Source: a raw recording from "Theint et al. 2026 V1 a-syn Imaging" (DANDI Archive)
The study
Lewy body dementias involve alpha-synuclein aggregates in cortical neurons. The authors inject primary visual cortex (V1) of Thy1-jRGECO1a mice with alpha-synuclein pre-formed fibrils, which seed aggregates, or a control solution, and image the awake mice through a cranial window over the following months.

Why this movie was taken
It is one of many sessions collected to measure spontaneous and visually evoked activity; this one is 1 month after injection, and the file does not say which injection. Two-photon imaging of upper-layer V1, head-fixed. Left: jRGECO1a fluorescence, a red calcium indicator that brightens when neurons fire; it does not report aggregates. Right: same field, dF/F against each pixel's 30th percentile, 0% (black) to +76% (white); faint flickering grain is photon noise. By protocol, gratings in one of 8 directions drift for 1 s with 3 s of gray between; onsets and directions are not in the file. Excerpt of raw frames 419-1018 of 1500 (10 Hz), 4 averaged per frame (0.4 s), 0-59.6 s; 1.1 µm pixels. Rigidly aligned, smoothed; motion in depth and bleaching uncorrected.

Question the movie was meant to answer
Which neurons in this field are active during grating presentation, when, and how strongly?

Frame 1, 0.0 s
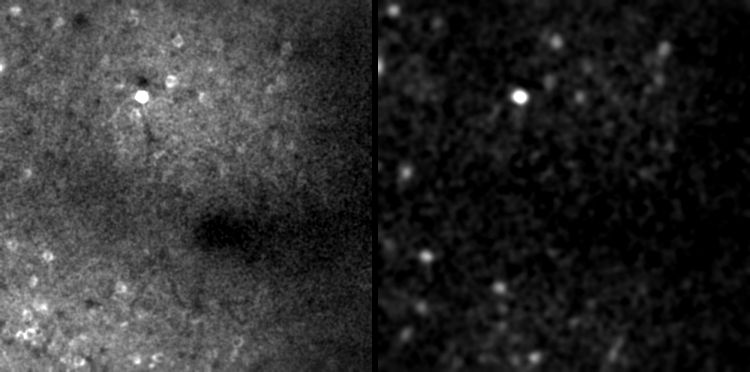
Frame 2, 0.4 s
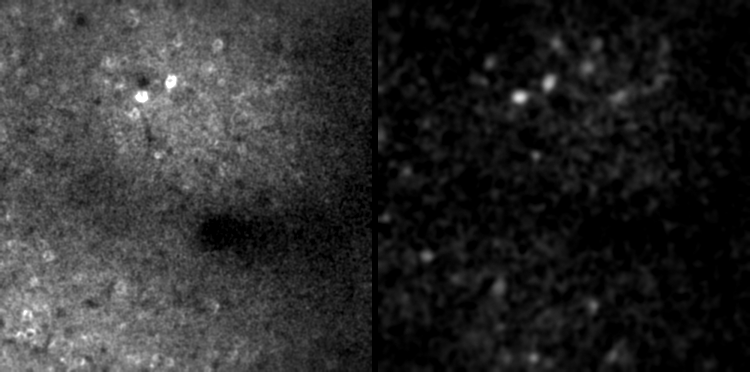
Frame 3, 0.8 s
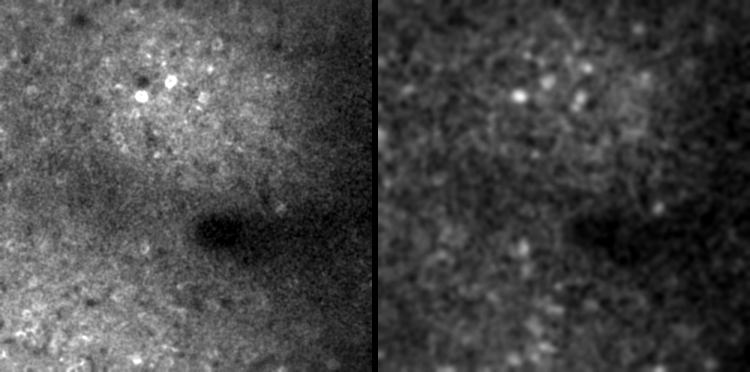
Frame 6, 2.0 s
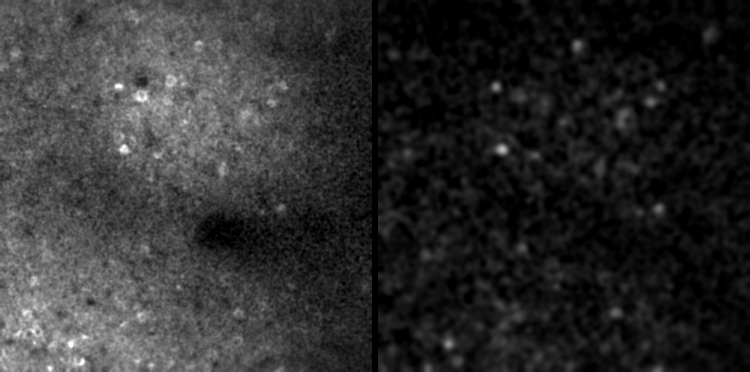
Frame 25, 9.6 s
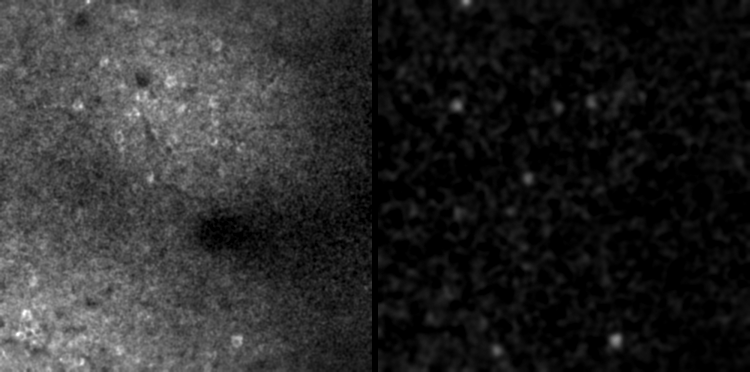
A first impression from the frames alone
Strongest neuron fires mainly in the late gray interval, before the expected grating response. Frames: placed on the inferred 4 s cycle (shared response about 0.8-1.6 s into each cycle), this cell's bouts at 0.0, 3.2 (weak), 14.8-15.2, 31.2-32.4, 38.4-38.8, 39.6, 43.2-43.6, 48.0 and 56.0 s nearly all fall about 2.4-4.4 s into the cycle. It is a ring again while the ensemble responds. The weaker 12.8 s bout, at response onset, is the exception. The notes called this firing spontaneous or arousal-linked, but it looks phase-locked and opposite to the grating-driven cells. Inference: it may prefer the gray screen, be suppressed by gratings and rebound, or ramp up in anticipation of a regularly timed stimulus. Which of these applies is unknown.

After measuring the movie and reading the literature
Bright neuron fires off-beat, but not uniquely
In one minute of recording, 8 of 10 bursts of one active mouse visual-cortex neuron began in the half of the stimulus cycle before its neighbours' main response, but half of the cycles had no such burst, other cells do the same, and the missing stimulus log means the cause is untested.

The test that would settle this, alignment to the stimulus log with behaviour, cannot be run: neither is in the file. What follows concerns one cell in one minute.

The neuron beneath the dark spot is genuinely active. It changes from ring to filled soma and fine processes below it light up. It is not demonstrably the strongest: clipping hides its peaks, and it ranks fourth of 67 regions in summed activity.

The reader's 4 s clock is right. Activity patterns recur at every multiple of 4 s, most strongly at 32 s, as expected if eight directions came in a fixed order (the order is my inference). Twenty-one of 67 regions repeat at 32 s, with reliable responses at 0.8-2.0 s. This neuron does not (r=0.13), so it is not clearly direction-driven.

Eight of its ten bouts start in the late half-cycle, 7 of 9 without the one cut by the clip edge (p=0.055 and 0.09). None of 25 active frames falls at phases 1.2-2.0 s, a silence unlikely by chance placement (p=0.008); this avoidance is the best-supported part. Whole-trace tests agree (p=0.006-0.027). Against it, onset tests give p=0.2-0.3, the per-cycle comparison p=0.12, half of the cycles have no late bout, and locking is almost absent in the first 28 s (vector strength 0.13). Cell and window were chosen by eye, so all p-values flatter the claim.

The neuron is not exceptional. Sixteen of 67 regions, itself included, share a similar phase, and 7 of the 10 most active regions lock to the cycle. Focus, drift, neuropil and clipping do not explain the pattern. Frame averaging cannot create it, but the 60 s excerpt could exaggerate it.

'Late gray' remains inferred. Population phase differs across recordings, so an onset response, with the main group late or at offset, is not excluded; the wide spread of bout starts makes it less likely.

The economical account is irregular bouts biased away from the time when neighbours respond; whether by suppression, state or chance is untested. If real, it has precedent: stimulus-off neurons, some ramping to the next stimulus, in PMC12094227, and late-gray ramping present before training in PMC10849505. PMC7043888 reports that such ramping is rare in excitatory cells. Anticipation has only a weak hint, 6 of 7 later against 2 of 7 earlier cycles (Fisher p=0.10). The source paper could not be opened, and the cell was not recovered at three or five months. It is a modest lead for someone with the log.

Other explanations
1. Grating-onset response, with the main group late or offset-driven (about 15%). For: the cell leads by 1.35 s, near the 1 s grating duration; stimulus clock unknown; population phase in raw time differs between movies (2.8 s here, 3.8-0.3 s elsewhere). Against: bouts start from phase 2.4 s, too spread for onset; poor 32 s repeat; reliable responses at 0.8-2.0 s have the width expected of a 1 s grating (inference).
2. Rebound after grating offset (about 7%). Against: most bouts start over 1 s after the main response peak; 7 of 14 cycles have none.
3. Anticipation (about 4%). For: more late-phase cycles in the second half (6 of 7 against 2 of 7), but Fisher p=0.10. Against: bouts variable in start and missing in half of the cycles. Test needed, jittered or omitted gratings: cannot be run.
4. Running or arousal: inside the best explanation; not testable, no behaviour channel.
5. Depth movement, neuropil over-subtraction or display clipping (about 3%): disfavoured by checks, though focus correlates weakly (r=0.26).

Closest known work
Nearest: PMC12094227 (opened): mouse visual cortex including V1, electrophysiology. STIM-OFF clusters are suppressed during images and raised between them, one ramping to a maximum at stimulus onset then inactivating; includes pyramidal cells, not stimulus-specific, more running/pupil-modulated. Same: between-stimulus firing, quiet at response time, no clear direction repeat. Differs: logged stimuli, thousands of units, natural images, short intervals.
PMC10849505 (opened): L2/3 V1 two-photon; a subpopulation ramps toward the end of an 800 ms gray, present at baseline and unchanged by training.
PMC7043888 (opened): VIP cells ramp before familiar images; rare in excitatory cells.
PMC8643497 (opened): fibril mice, somatosensory cortex; more spontaneous activity; no phase result in the passages read.
Left as new: at most one cell with a 4 s grating cycle and jRGECO1a; nothing conceptual.

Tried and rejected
0.25 Hz peak of the cell as proof of locking: rejected, since event ISI shuffles give p=0.21-0.26 and the best event period is 4.3 s. Direction tuning through the 32 s repeat: r=0.13, though the same test finds 21 other ROIs. Fixing grating onset from other movies: raw-time phases disagree. Pooled transient-phase histograms: uninformative on one cell. Tracking to 3 and 5 months: failed. Clipping as the source of locking: rejected by capped and binary traces. Focus, shift, neuropil and vessel controls: no artefact explanation. Growth over the clip: Fisher p=0.10.

